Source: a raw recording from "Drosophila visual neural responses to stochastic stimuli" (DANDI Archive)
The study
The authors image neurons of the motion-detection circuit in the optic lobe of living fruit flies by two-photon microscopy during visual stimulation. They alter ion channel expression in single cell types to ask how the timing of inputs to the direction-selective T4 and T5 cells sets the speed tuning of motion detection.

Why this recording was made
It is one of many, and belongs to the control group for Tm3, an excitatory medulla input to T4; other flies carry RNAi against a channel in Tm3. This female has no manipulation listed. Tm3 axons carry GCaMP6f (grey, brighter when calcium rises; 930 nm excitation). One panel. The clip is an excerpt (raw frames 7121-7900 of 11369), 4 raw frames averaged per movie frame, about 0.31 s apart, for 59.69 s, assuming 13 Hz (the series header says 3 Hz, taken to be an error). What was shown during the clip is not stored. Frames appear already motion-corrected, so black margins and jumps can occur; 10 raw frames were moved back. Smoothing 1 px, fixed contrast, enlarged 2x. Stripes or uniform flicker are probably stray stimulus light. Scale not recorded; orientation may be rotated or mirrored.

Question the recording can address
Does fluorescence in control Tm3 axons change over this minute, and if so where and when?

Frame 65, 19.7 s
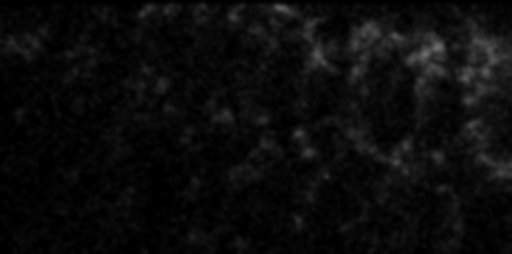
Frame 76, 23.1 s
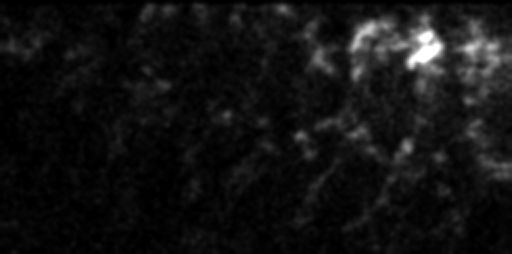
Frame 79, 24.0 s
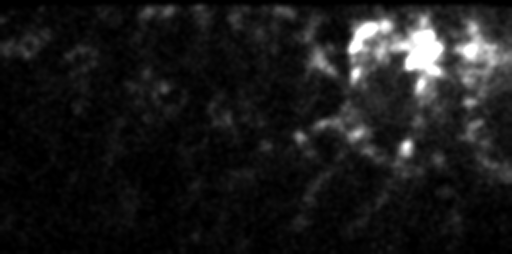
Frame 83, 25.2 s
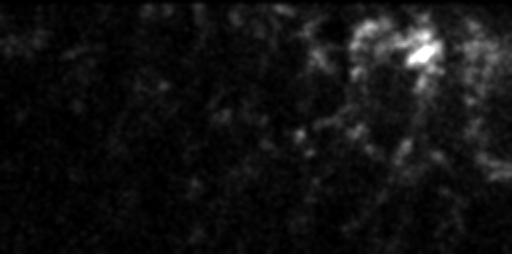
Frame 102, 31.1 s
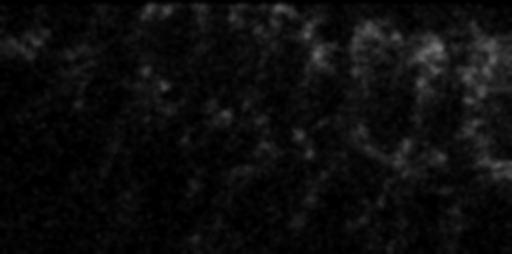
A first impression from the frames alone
One local, off-schedule surge, the strongest signal of the minute, sustained for about 2 s. Seen: boutons dim at 22.2 s brighten in place from 22.5 s, saturate the display by 23.1 s, spread over a connected-looking ring of clusters and a deeper bouton by 24.0 s, and collapse by 25.2 s. Distant columns stay near rest after one brief flicker. It happens once, outside the roughly 10 s spacing. Known: Tm3 is usually described as a graded ON cell, and a large local plateau is not an obvious response to a stimulus that drives the whole field weakly. Inference: it could be one cell, or a few coupled cells, entering a regenerative or plateau-like calcium state, since the shallow and deep structures rise together; a bright stimulus feature within a small receptive field; input linked to the fly's own movement; or a differently tuned cell also labelled by the driver.

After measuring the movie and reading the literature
A two-second local calcium burst in Tm3 axons
Once in one minute, one patch of Tm3 nerve endings in a control fly's visual system brightened four- to five-fold for about two seconds while most of the imaged field stayed quiet; what triggered it, and whether it was one cell, cannot be read from the recording.

What is missing comes first. The claim that this surge is internally generated needs the stimulus log and a movement record; the claim that it is one cell needs single-cell labelling. None is available, and the one identity test I could run, resting correlation, gave no support.

Tm3 neurons carry brightness-increase signals to T4 motion detectors. In this control fly the labelled axons mostly flicker together, with flashes on a roughly 10-second cycle. In 1 of 6 cycles something different happens. From frame 76 (23.1 s) an arch of boutons, its neighbouring cluster, the inner-upper part of the outermost cluster, a deeper bouton and a thin process rise to about 4-5.5 times their usual brightness, peaking at frames 79-80 and staying above half maximum for 1.2-2.5 s. Unclipped footprint pixels reach 3.03 dF/F, against 0.42-0.79 at the other five cycle times.

It is not a display or focus accident. The left half keeps its position and pattern, 35 of 37 event spots lie on resting bright structure, and the rise is present in unclipped pixels. Against this, 12 of 37 spots are over 7 px from any resting peak, so a second labelled cell type is possible. The surge is near-synchronous: one time course explains 90% of unclipped variance and shallow and deep spots do not differ significantly (p = 0.20), though the deep bouton may lag by up to about 0.6 s. The decay is slower than first described.

The best reading is a local calcium burst in one or a few neighbouring Tm3 cells. The connectome paper I opened shows Tm3 to be multicolumnar, which permits but does not prove this.

The trigger is open. The surge starts 4-5 frames before the predicted flash, but a stimulus window may already be open, and a stimulus that differs between cycles would explain a single occurrence. Displaced frames occur within all 5 scored local episodes across the control clips, one of them probably pure displacement. Here the rise precedes the displaced frames, and most displaced bouts in 15982406 have no surge. Movement could be cause, companion, or a registration error provoked by the bright patch.

A clear similar surge appears in 1 of 5 other movies (control 15982310), 2 are ambiguous, and the 2 RNAi clips have none. That supports no statement about genotype or about Tm3 in general. The source paper could not be read; its abstract does not mention this. Interest is moderate.

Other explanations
1. Local visual drive (40%). For: Tm3 is visually driven; the surge overlaps the predicted response at frame 80-81. Against: it starts 4-5 frames earlier and the footprint gives 0.42-0.79 dF/F at the 5 other cycle times against 3.03 here. If the stimulus differs between cycles, a single occurrence does not count against it. Untested without the stimulus log.
2. Fly movement as cause or companion (within the 50%). For: every scored local episode contains displaced frames (5 of 5). Against: the rise precedes the displaced frames here; frame 79, the brightest, is not displaced; most displaced bouts in 15982406 (for example frames 66-68, 89-91, 138-141) have no episode. A bright patch could also have misled the depositors' registration, reversing cause and effect.
3. Focus or displacement artefact (5%). Against: the left half keeps position, sharpness and pattern, and 35 of 37 spots sit on resting structure. For: 12 of 37 spots are over 7 px from a resting peak, and the checked left half is not the event region itself.
4. Another labelled cell type (15%). For: the thin process is dim at rest (base 14), and 12 of 37 spots lack a nearby resting peak. Against: most spots sit on resting structure. Not excluded.
5. Travelling wave (under 10% here). For: the deep bouton's possible late rise; in 15982310 columns recruit in steps from frame 170 to 178. Against: no significant lag here, and a non-monotonic order there.

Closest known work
Nearest opened: PMC5435463 (passages), the ON-pathway connectome: Tm3 is multicolumnar with wide M1 and M5 collaterals. Same: it allows a footprint over several columns. Differs: anatomy only. Left as new: one local, several-fold, roughly two-second surge in control Tm3 axons. 
PMC9651947 (opened passages): self-movement modulates fly visual projection neurons; differs in cell class and in being gain suppression. 
PMC11265795 (opened passages): confined aberrant calcium microwaves in mouse hippocampus after viral indicator expression; differs in species, expression method and slow travel. 
PMC13211874 (opened; search words gave no match). 
Search abstracts only, not opened: PMC5604087 (epileptiform events in GCaMP6 mice), PMC3012687 (intrinsic activity in the fly brain), PMC11452489 (plateau-linked calcium transients in culture). 
The search allowance was used up and is not exhaustive; failure to find is weak evidence of novelty.

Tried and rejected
Focus or displacement as the whole explanation: rejected. Saturation creating the event: rejected from unclipped pixels. Repeat within this minute: none, by a fit that sees the event strongly. Propagation: no significant shallow-to-deep lag (p = 0.20); a sub-0.6 s lag in the deep bouton is not excluded. One cell from resting correlations: unsupported. Stimulus phase from other flies' 10 s cycle: inconclusive. Candidate at frames 151-154 of 15982310: set aside as displacement. Controls against RNAi: not interpreted, since there is one clip per fly and displacement is rarer in the RNAi clips.

